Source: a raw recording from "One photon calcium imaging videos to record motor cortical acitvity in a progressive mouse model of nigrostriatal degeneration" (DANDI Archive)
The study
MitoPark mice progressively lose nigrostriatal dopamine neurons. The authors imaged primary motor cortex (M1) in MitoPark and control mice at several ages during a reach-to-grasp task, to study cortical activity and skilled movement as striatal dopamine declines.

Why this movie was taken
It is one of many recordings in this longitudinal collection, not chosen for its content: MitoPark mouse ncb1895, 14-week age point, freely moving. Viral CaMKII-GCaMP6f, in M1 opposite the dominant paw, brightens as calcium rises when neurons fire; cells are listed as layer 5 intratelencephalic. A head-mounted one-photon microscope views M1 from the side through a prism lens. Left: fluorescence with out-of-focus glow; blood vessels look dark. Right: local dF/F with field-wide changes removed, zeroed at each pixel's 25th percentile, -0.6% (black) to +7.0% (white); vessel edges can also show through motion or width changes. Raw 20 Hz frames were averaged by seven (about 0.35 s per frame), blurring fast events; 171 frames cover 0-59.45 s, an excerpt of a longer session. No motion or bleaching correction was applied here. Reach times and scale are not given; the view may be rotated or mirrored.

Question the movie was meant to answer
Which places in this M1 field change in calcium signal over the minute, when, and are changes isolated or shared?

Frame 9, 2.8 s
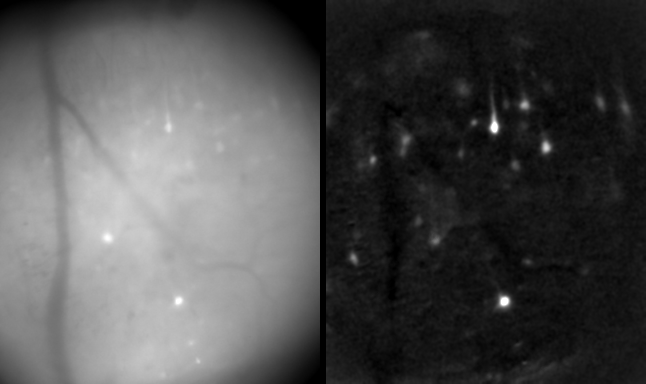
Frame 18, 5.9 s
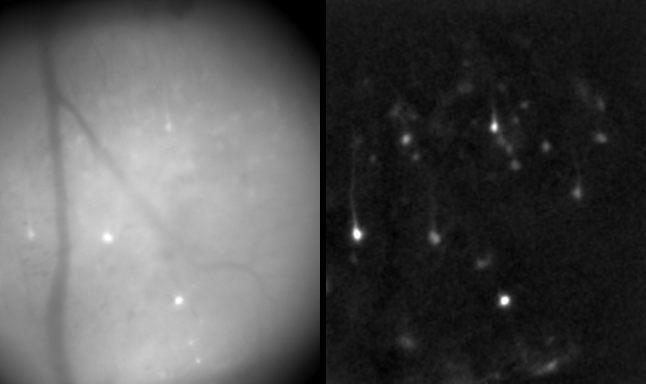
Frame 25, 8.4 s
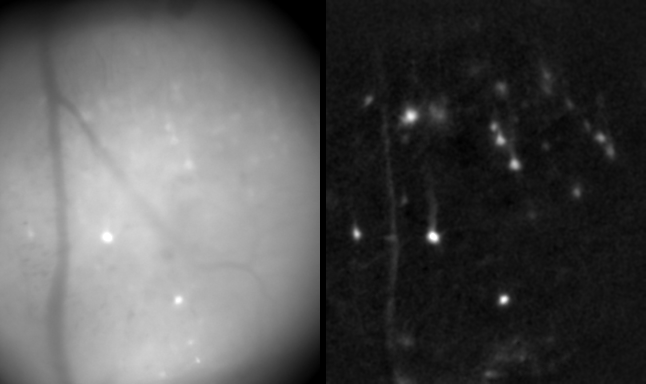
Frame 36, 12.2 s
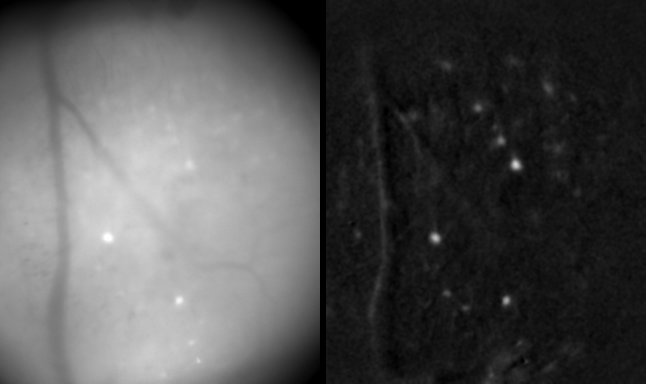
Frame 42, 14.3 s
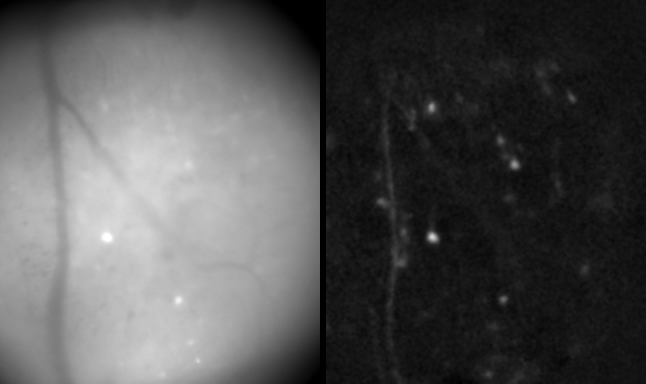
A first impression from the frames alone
Peak activity passes in order down a nearly straight row of about five sites over some 25-30 s. Seen: the leader dominates at about 1-5 s; two small middle sites are lit at about 6-10 s; the deepest row neuron dominates from about 8-12 s and returns around 16-20 s; then a separate soma slightly deeper on the same line is brightest at about 25-30 s. The last two somata sit at slightly different positions and can both be seen faintly at 23.8 s. The order follows position along the row. This is far too slow for direct synaptic propagation (established knowledge). Inference: it could be a slow ordered sequence, independent bursts that happen to be ordered, or a slow focus change along the row. The middle beads could also be pieces of an oblique dendrite, since the last soma has a process tilted along the row. The leader's return at 42 and 52 s shows no clear repeat of the order.

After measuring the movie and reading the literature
Row of neurons brightens in chance-like order
Five bright spots lying in a line in one mouse's motor cortex peaked in roughly, but not exactly, the order of their positions over about 25 seconds; the order did not recur within the minute, and tests could not tell it from chance.

What would decide this, the same row across the whole session and the times of reaches, was not available. The claim is therefore narrow: in this one minute, the order along this row cannot be told from chance.

The row is real. Five of five sites lie within 2 px of a line and brighten far above noise. Their peaks fall at 3.9, 8.8, 22.8, 17.1 and 28.7 s, so 9 of 10 pairs follow position, but the third and fourth sites are reversed. By centre of mass the fourth precedes the second and third, and the first and fourth are already lit when the clip opens.

Some results favour the order. One demixing gave all five centres of mass in sequence, and four sites are strictly ordered by peak however measured. With trace baselines removed, that demixing again reversed the third and fourth sites, with the middle three within about 1.5 s of one another. Shifting the traces independently matches the peak order 6-9% of the time, before any penalty for having picked the row.

The spots are mostly separate cells. The second rises with the fourth near 8 s but stays low during its 17 s burst, and later fires with its own process. The third may be soma or bead. Their correlations (second-fourth r = 0.65, p = 0.06) mean full independence is not shown. Small shifts and stable focus argue against artefact, but an overlapping cell probably contributes to the fourth site (inference).

Across the field, 0 of 5 five-site rows are strictly ordered and 2 of 19 four-site rows are, against 1.4 expected. No excess appears in the 2 informative movies of the other 5. This search would usually catch two or three ordered five-site rows here, but a single one only about a fifth of the time. In 0 of 2 later bouts of the leader did the others follow.

Averaging seven frames cannot produce gaps of seconds; a one-minute excerpt and projection through depth could make unrelated cells look like an ordered row (inference).

The nearest opened paper, PMC9620742, found spatially distributed onsets and no distance-dependent correlation in mouse layer 5B motor cortex. Minute-scale sequences in entorhinal cortex were likewise not anatomically ordered (PMC10781645). The source passages read contain no spatial-order analysis. Nothing new is established; what drives each burst is untested.

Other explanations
(1) Cells tied to successive phases of behaviour, without a spatial rule, about 15%: plausible in a reaching session; untestable without reach times. 
(2) A real slow spatially ordered sequence, about 5%: 9 of 10 pairs ordered by peak is for it; C/D reversal, early D and C, no repeat, and the shift tests are against. 
(3) Middle beads are dendrite of a neighbouring cell, affecting some sites only: under 10% for B, about 30% for C. B rises with D near 8 s but falls to 0.7-1.5% during D's 17 s burst (about 0.3-0.9% demixed), is active at 28-33 s when D is off and then shows its own upward process. C flashes alone at 22.8 s as a compact spot with no process; soma or bead cannot be decided, and NMF did not isolate it. 
(4) Focus change or drift, about 2%: shifts at most 0.5 px per axis, sharpness CV 2.7%, vessel contrast 0.21-0.235. Contrast does drift slowly, but without the selective rise and decay of single spots. 
(5) Overlap: probably contributes to D at 17 s, where a second source is inferred.

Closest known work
Nearest: PMC9620742 (opened in passages). Same: mouse forelimb motor cortex layer 5B IT and PT neurons; onsets spatially distributed in each field, correlation independent of distance, no spatiotemporal clustering. Differs: two-photon, sub-second timing around a lever task, non-parkinsonian, no rows tested over 25 s. 
PMC10781645 (opened in passages): minute-scale sequences in medial entorhinal cortex, repeated, and shown not to be travelling waves; absent in visual cortex. 
PMC13252005 (opened in passages): source; no ordering analysis found. 
PMC6510340 (abstract only): sequential firing in macaque M1 during sleep. PMC4443713 (abstract only): primate motor cortex spike patterning consistent with beta waves. 
Left as new: nothing established; only the untested possibility that this one chain is recruited in order.

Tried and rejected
Demixing by aperture, three Gaussian footprints and NMF; NMF lost C. Three time windows and three timing measures, with circular-shift nulls. Focus, drift and brightness checks. Field-wide row search in 6 movies with two nulls; 3 of them (other2, other3, other6) had 0-2 four-site rows and are uninformative. Power was measured with implanted sequences. Near-pair timing in other5 was p = 0.03, uncorrected over six movies, in a movie that moved up to 4.5 px; five-site rows within one inversion by centre of mass there were 14 against 8.3 expected, p = 0.08. Neither was pursued.
Excerpt and processing: 0.35 s averaging cannot create gaps of 5-25 s. The traces come from the raw-fluorescence panel, so the dF/F display did not create the order. The one-minute excerpt could: it cuts off A and D already lit, and only one pass is seen. One-photon projection through depth can also align unrelated cells into a row.

